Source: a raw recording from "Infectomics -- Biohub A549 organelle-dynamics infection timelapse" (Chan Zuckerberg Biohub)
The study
Live human lung adenocarcinoma A549 cells carrying fluorescent reporters were filmed in 3D over time on Mantis, a combined label-free and light-sheet microscope, in three conditions: uninfected, dengue virus (MOI 5) and Zika virus (MOI 5), with 81 fields each. The collection records organelle and cell dynamics during infection; this field was not chosen for what it shows and may be uneventful.

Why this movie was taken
It is one field of the Zika well (B4, MOI 5). Left panel: fluorescence, green = CAAX-mScarlet (plasma membrane), magenta = H2B-IFP (nucleus). Right panel: label-free phase of the same field, one plane. No channel reports which cells are infected. 0.260 µm per pixel; 11 frames, 120 min apart, from 5 h to 25 h after infection (taking the archive's 'hours post perturbation' as the first frame). Virus was added before filming. Fluorescence is a projection that may not span the cells' whole depth, shown at gamma 0.7 with fixed contrast; the brightest parts can saturate. Bleaching, drift and focus are uncorrected. Fields of one well can overlap, so they are not independent replicates.

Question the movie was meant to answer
Do the shape, membrane, nuclei, number or behaviour of cells in a Zika-exposed culture change between 5 h and 25 h, and if so, how and when?

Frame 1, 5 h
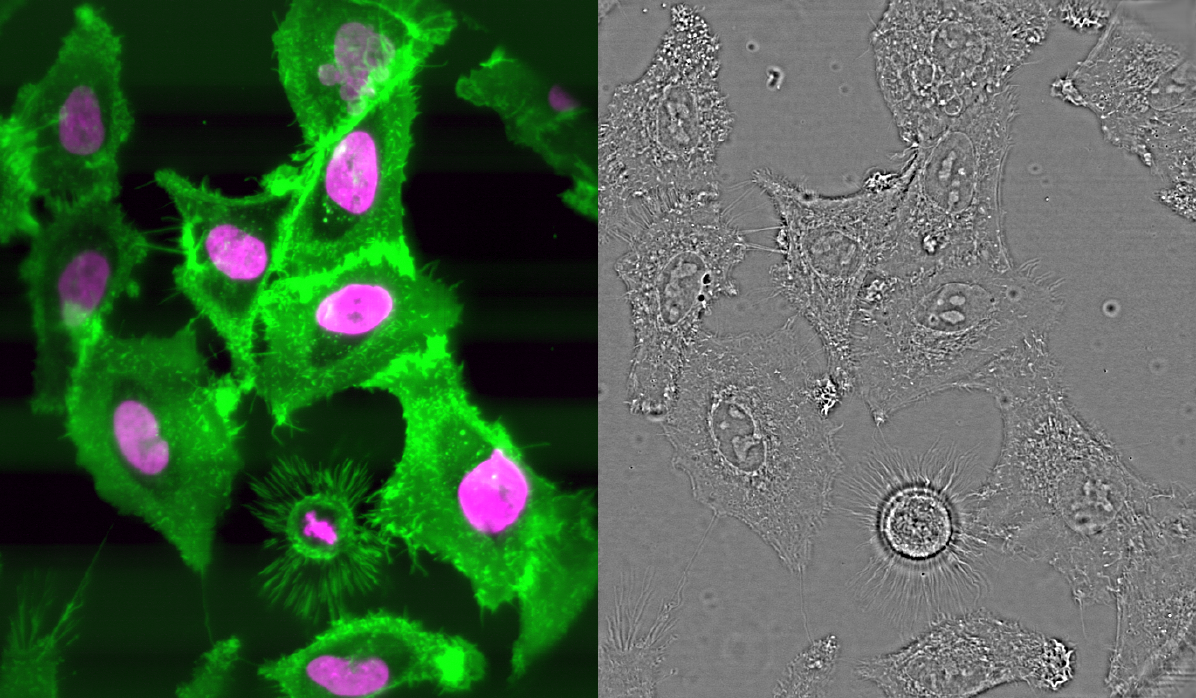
These A549 cells are epithelial lung carcinoma cells growing as a sparse, loosely connected sheet. Each adheres through a flattened body, moves by extending its margins, and rounds up to divide. CAAX-mScarlet sits in the inner leaflet of the plasma membrane, so it reports surface folds and contacts; H2B-IFP marks chromatin. In other work, Zika enters by endocytosis, replicates on remodelled ER membranes, and releases new virions after roughly 12 to 24 h, with rounding, vacuolation or death often coming later. The movie therefore asks whether shape, division or survival changes across that first cycle, although nothing here identifies an infected cell.

At 5 h the culture looks healthy. Most cells are well spread, with smooth oval nuclei, distinct nucleoli in phase, and short microvillus-like projections and filopodia. Membrane signal is strongest where neighbours meet or overlap and in ruffled tips, where folded membrane stacks up. One cell is in mitosis: its H2B is condensed into a compact central mass, its body is round, and radiating retraction fibres still tether it to its former footprint. A cell near the upper edge has a lobed, fragmented-looking nucleus, probably from an earlier faulty division, which is common in cancer lines; this early, it is weak evidence for a viral effect.

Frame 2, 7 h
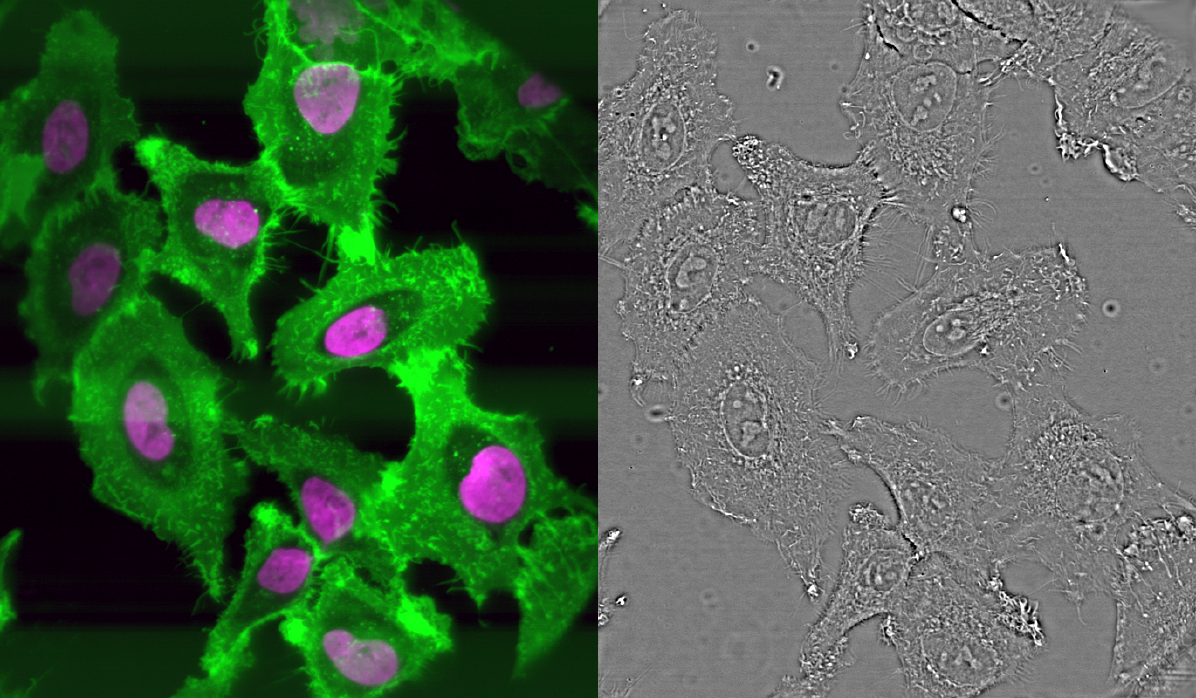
The mitotic cell has almost certainly completed division. Where it stood, two smaller cells now lie side by side, each with an interphase nucleus, and both have already flattened and put out ruffled margins. Anaphase fell between frames, but the nuclei support sisterhood: each is drawn to a point toward the other, and a thin neck of H2B spans the 2 to 3 µm between the points. Segregation was therefore probably not quite clean, leaving a chromatin bridge, which is common in cancer lines and needs no viral cause. The retraction fibres seen earlier probably guided the respreading, since they keep adhesions to the old footprint.

Elsewhere the cells are loosening their contacts. The three central cells that overlapped broadly have pulled apart: the upper one has migrated away by about 20 µm, leaving a membrane-rich bridge to its lower neighbour, and fine filopodia or retraction fibres span the new gap. Actomyosin pulling against weak junctions probably drives this, as expected of motile A549 cells. The lobed nucleus has mostly left the field, so its fate is unknown. No cell rounds up or dies, and nothing points to a viral effect.

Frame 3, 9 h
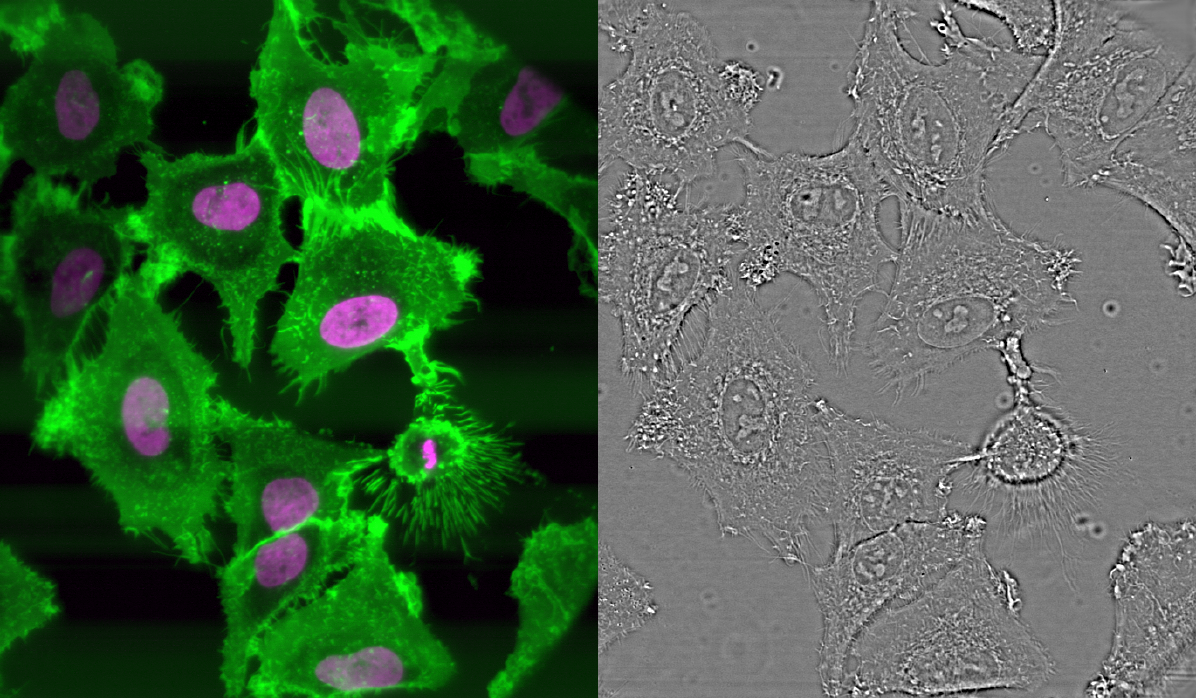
A second cell has entered mitosis and reached a metaphase-like state. It was broadly spread at 7 h, with a large, bright H2B nucleus that fits replicated DNA. Its chromatin is now a narrow bar, probably the metaphase plate seen edge-on, inside a small round body. This rounding is therefore mitotic rather than viral cell death. Mitotic rounding generally involves adhesion disassembly, cortical actomyosin tension and osmotic pressure, which make room for the spindle. The dense fan of retraction fibres marks the old footprint, while the broad contact with the central cell has thinned to a tether. Whether the chromosomes separate properly is not yet known.

The contact loosening noted at 7 h was not one-way: the upper and central cells have re-extended toward each other, meeting along a broad seam of finger-like membrane folds. The two probable daughters remain together, their nuclei nearly touching across a bright border. The other interphase nuclei stay smooth, with no evident viral damage.

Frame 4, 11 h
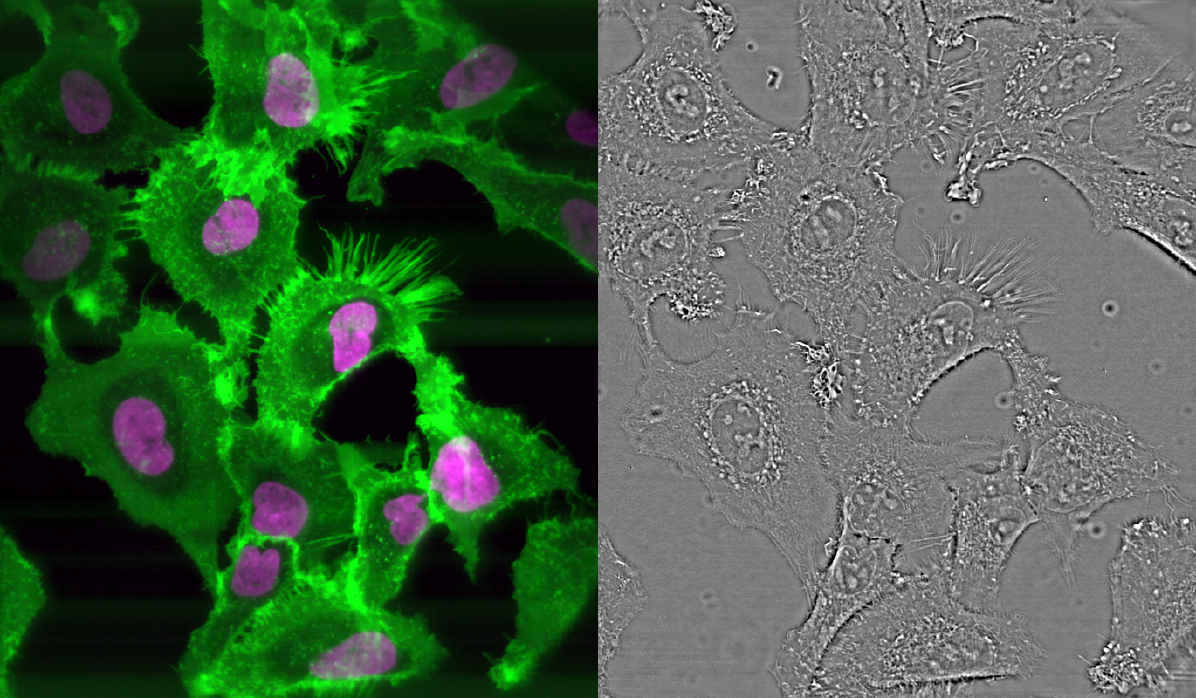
The second mitotic cell has divided, but not cleanly. Two spread cells with interphase nuclei occupy its former site, one still linked to the central cell along the old tether, and a short H2B strand joins the two nuclei. This is probably a chromatin bridge, left when some sister chromatin failed to separate, and it makes their sisterhood nearly certain. The smaller, indented nucleus has about half its partner's projected area, so chromatin may also have been shared unequally. Division and respreading still fit within two hours.

The central cell has let go of its upper neighbour, leaving a fan of retraction fibres where the seam had been, and now adheres more to the cells on its other side. The upper cell instead overlaps the neighbouring cell along a ruffled border, so contacts are being exchanged rather than lost. The central cell's smooth concave edge is probably a contractile actin arc strung between adhesions. Its nucleus has turned and kinked beside that edge, perhaps squeezed by cytoskeletal tension.

Several other nuclei are also notched. Zika's perinuclear ER remodelling might indent nuclei, but crowding, migration and recent division explain these equally well. No cell is visibly dying.

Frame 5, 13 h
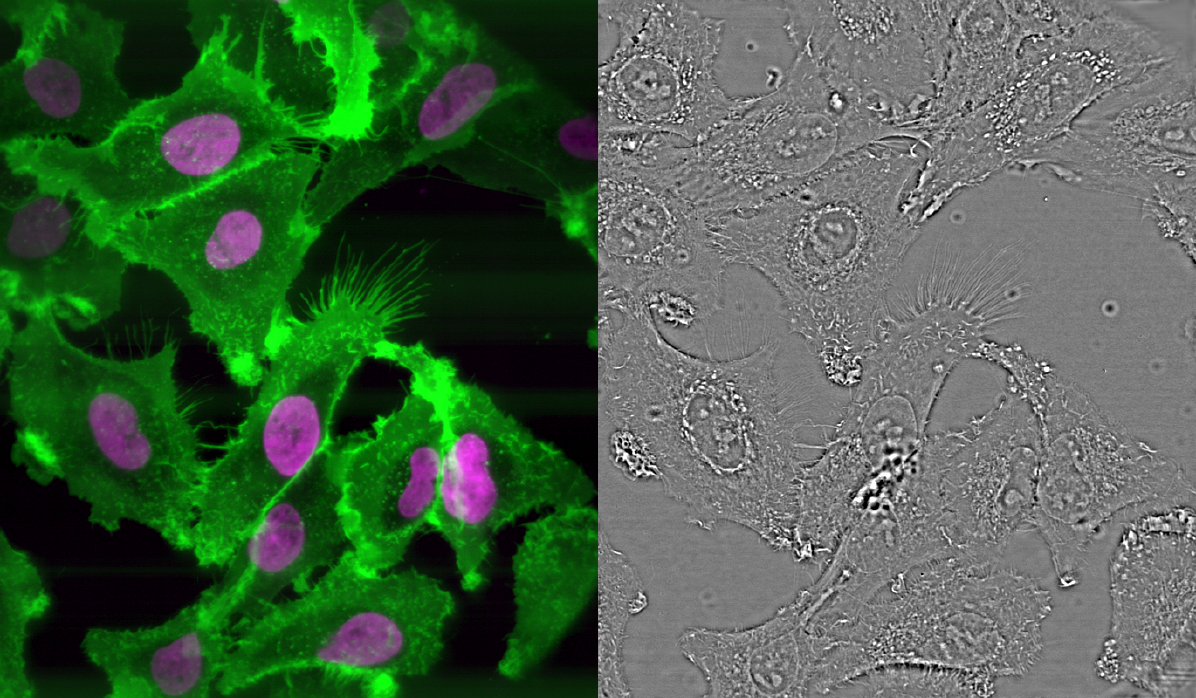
The culture is still rearranging by migration, and the central cell moved furthest. Its nucleus has travelled about 30 µm, to beside one probable daughter from the first division, while the body trails back to a persistent fan of retraction fibres. Its kinked nucleus is now a smooth oval, so the 11 h deformation was reversible and probably mechanical, which weakens a viral reading. The uppermost cell has swung alongside its neighbour, and their ruffled overlap has become one straight seam, suggesting a border under tension.

The first pair has separated as one daughter crawled away, yet a faint H2B thread still runs across the 23 µm between their nuclei, leaving the mover's nucleus as a pointed tip. Their chromatin bridge is apparently being drawn out by migration. The second pair has drawn together, their nuclei elongated and almost fused in projection along a shared membrane-rich border.

The novelty is a cluster of dark, round, vacuole-like bodies in phase, lying across the border between the central cell and the daughter below it. In other work Zika induces cytoplasmic vacuoles, but this position favours fluid or debris trapped between overlapping cells; macropinosomes are also possible. No cell is visibly dying.

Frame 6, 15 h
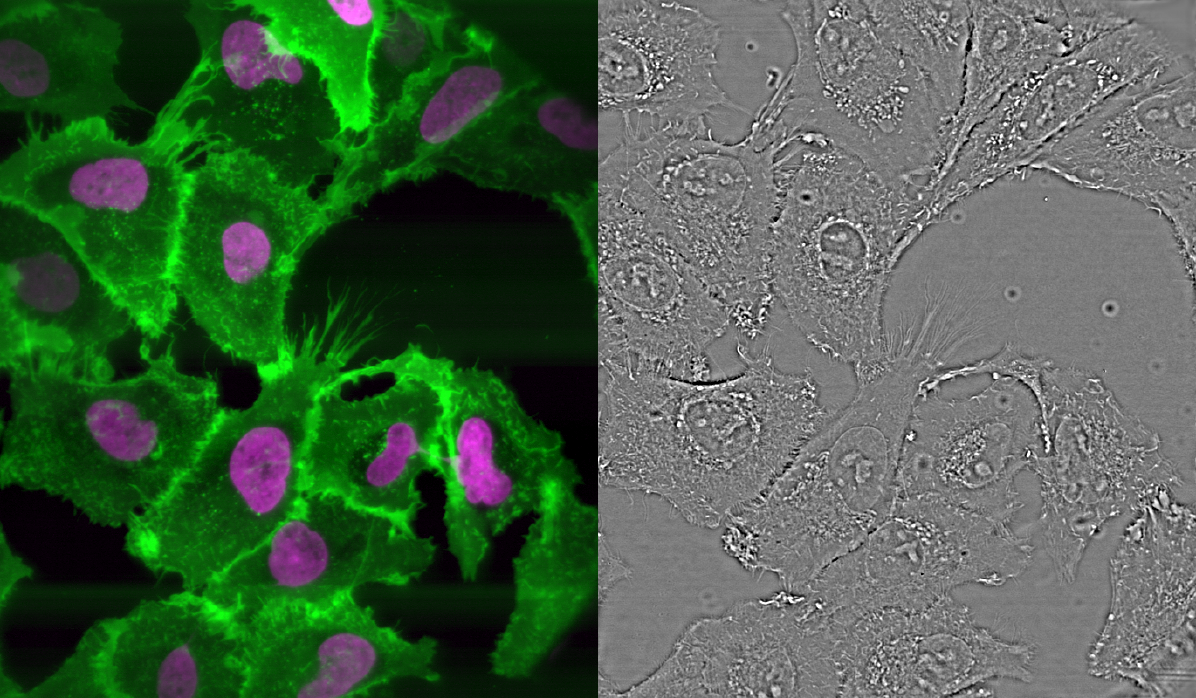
The vacuole-like bodies at the central cell's border are gone in phase, while that cell remains well spread with a smooth, if slightly angular, nucleus. Such quick loss fits macropinosomes or fluid trapped under overlapping cells better than progressive viral vacuolation, though a shift in the single phase plane could also hide them.

The central cell has broadened and joined its left neighbour along a long, finger-like seam, closing the gap that filopodia had spanned; its old retraction fibres are thinning as it withdraws. Contacts are therefore consolidating locally. A cell with a two-lobed nucleus now occupies the upper edge. It is probably not the one seen at 5 h, whose nucleus was a cluster of many small buds.

The second pair is separating, and this exposes the chromatin bridge between them: the smaller nucleus is drawn to a point from which a continuous H2B strand crosses to its partner. A membrane fold is unlikely, because the brightest membranes barely register in the H2B channel. The smaller nucleus also holds little more than a third of its partner's H2B signal. The first pair's thread is fainter but still spans about 30 µm. In other work such bridges stay intact for 3 to 20 h after division (PMC10131833). No cell is visibly dividing or dying.

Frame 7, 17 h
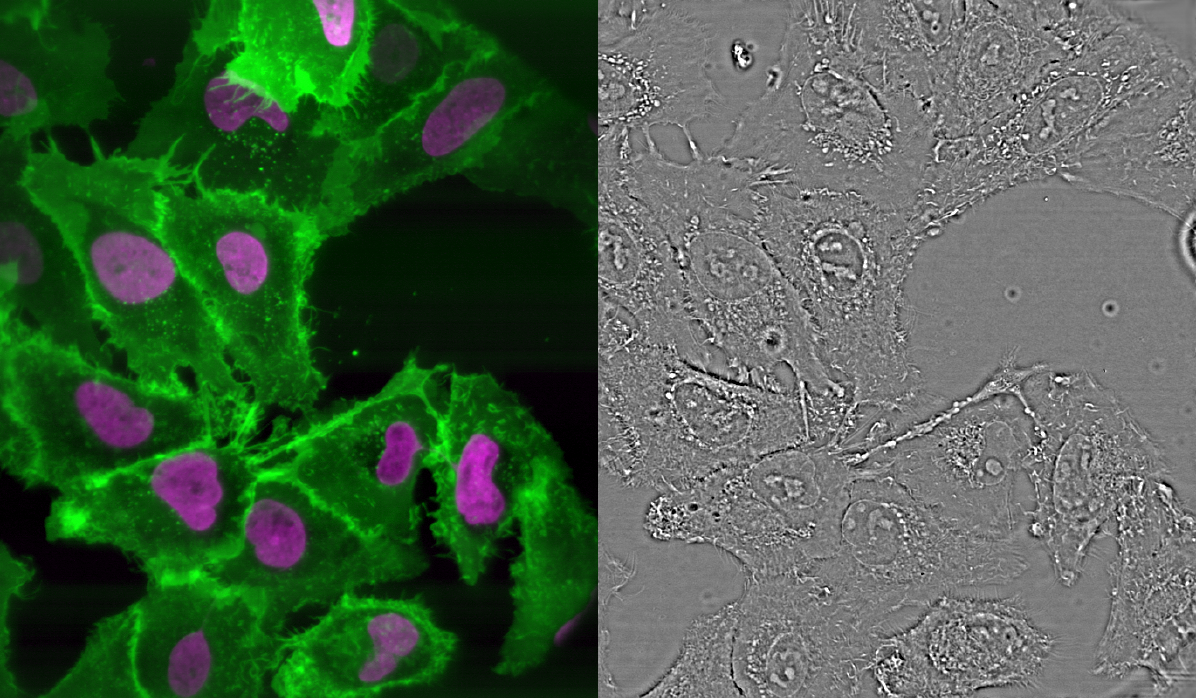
The central cell has finished pulling in its tail. Its fan of retraction fibres has gone and its nucleus has moved about 20 µm toward the cell's opposite, ruffled end. The left cell of the upper pair has advanced a similar distance, and both now extend into the gap, meeting the cells below in a tangle of fine processes. Adhesion release and actomyosin contraction at the rear, coupled to protrusion elsewhere, probably drive this exchange. The central nucleus is notched again, probably by mechanical strain given its recovery at 13 h.

In the second pair, the smaller cell has closed the hole beneath its free margin and drawn that edge straight, perhaps along an actin cable. The chromatin bridge persists as a thin H2B strand, now stretched to about 8 µm, and its nucleus keeps a slight point. The first pair's fainter thread also survives.

A lower cell has compacted into a thicker, sharply bordered oval. Its chromatin is lobed but uncondensed, so retraction, early rounding or stress all remain possible.

The upper nucleus is still two-lobed in H2B, with the smaller lobe bent away beside a patch of CAAX puncta, although a bright neighbour overlies part of it and phase shows only an oval.

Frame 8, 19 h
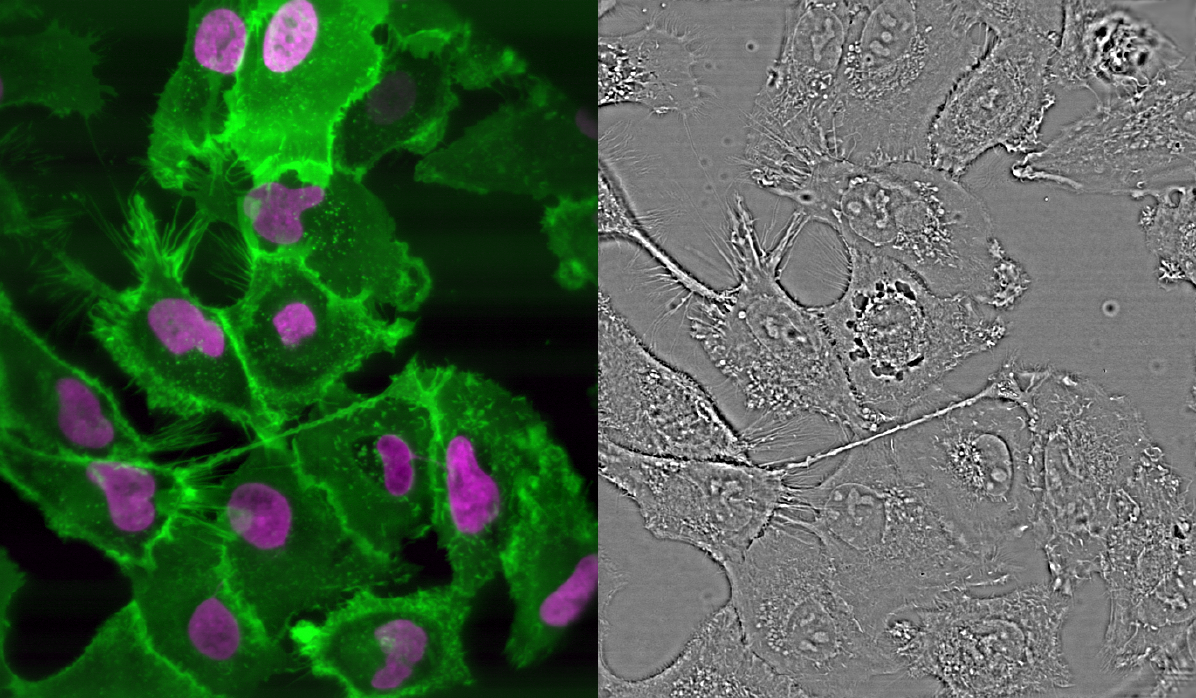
The right-hand cell of the upper pair now shows the most suspicious change so far: dark, vacuole-like bodies ring much of its nucleus in phase. No CAAX-rimmed vacuoles are evident, which argues weakly against macropinosomes. In other work, Zika causes ER-derived vacuolation that can end in paraptosis-like death (PMC6971992), so this could be an early cytopathic effect; general stress is also possible. Its H2B outline has fallen from about 190 to 110 µm² and looks angular, but total H2B signal fell by two fifths as well. Stable histone is unlikely to vanish so fast, so the thickening cell has probably lifted part of the nucleus out of the projected depth, rather than shrinking it. The cell remains attached.

A blurred cluster of dark bodies at the upper right edge has no nucleus of its own and lies out of focus, so it is probably a body resting above the sheet and should not be counted as a second affected cell.

The pair's left cell has contracted, leaving fans of retraction fibres, and its nucleus has become notched, probably through strain. Both daughter pairs keep their chromatin strands. The upper lobed nucleus has moved clear of its bright neighbour, its notch facing a cluster of CAAX puncta. The compact lower cell has not condensed its chromatin, making mitotic entry less likely.

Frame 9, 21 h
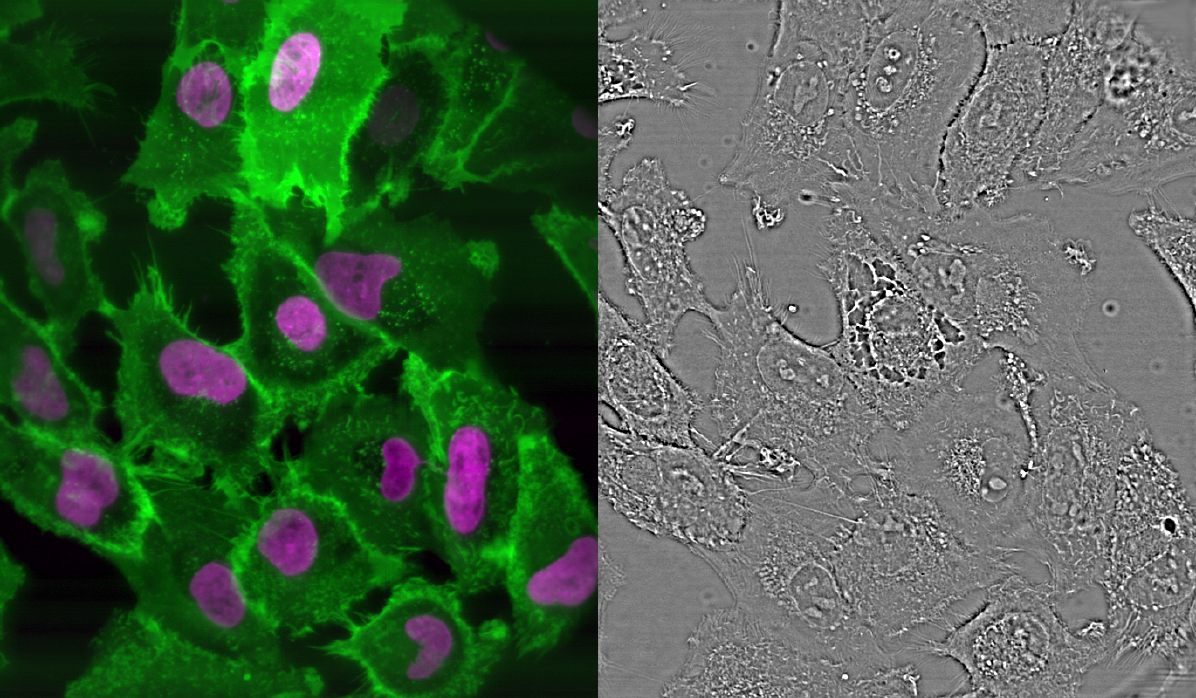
The right-hand cell of the upper pair is vacuolating further: in two hours the separate dark bodies around its nucleus have grown into a network of angular clefts filling the perinuclear cytoplasm. The clefts still lack CAAX rims, whereas a lone vacuole in a cell near the right edge does carry one, so such rims can be seen here and swollen ER fits better than macropinosomes. In other work, Zika drives such ER-derived vacuolation (PMC6971992), making this the movie's strongest candidate cytopathic effect, although infection is unproven and other ER stress could do the same. The nucleus argues against imminent death: it is again a larger, smooth oval with its H2B signal restored, so the 19 h change was reversible and probably one of depth, and the cell keeps its adhesions and neighbour seams.

The left partner's notch has also relaxed, again suggesting mechanical strain. The long membrane tether below the pair has gone, probably retracted or snapped, and cells are closing that gap.

The second pair's chromatin bridge still runs from the pointed nucleus to its partner, ten hours after it was first seen. The first pair's fainter thread is no longer visible although their nuclei have come back within 10 µm, so it has probably broken or been resolved. The compact lower cell remains uncondensed.

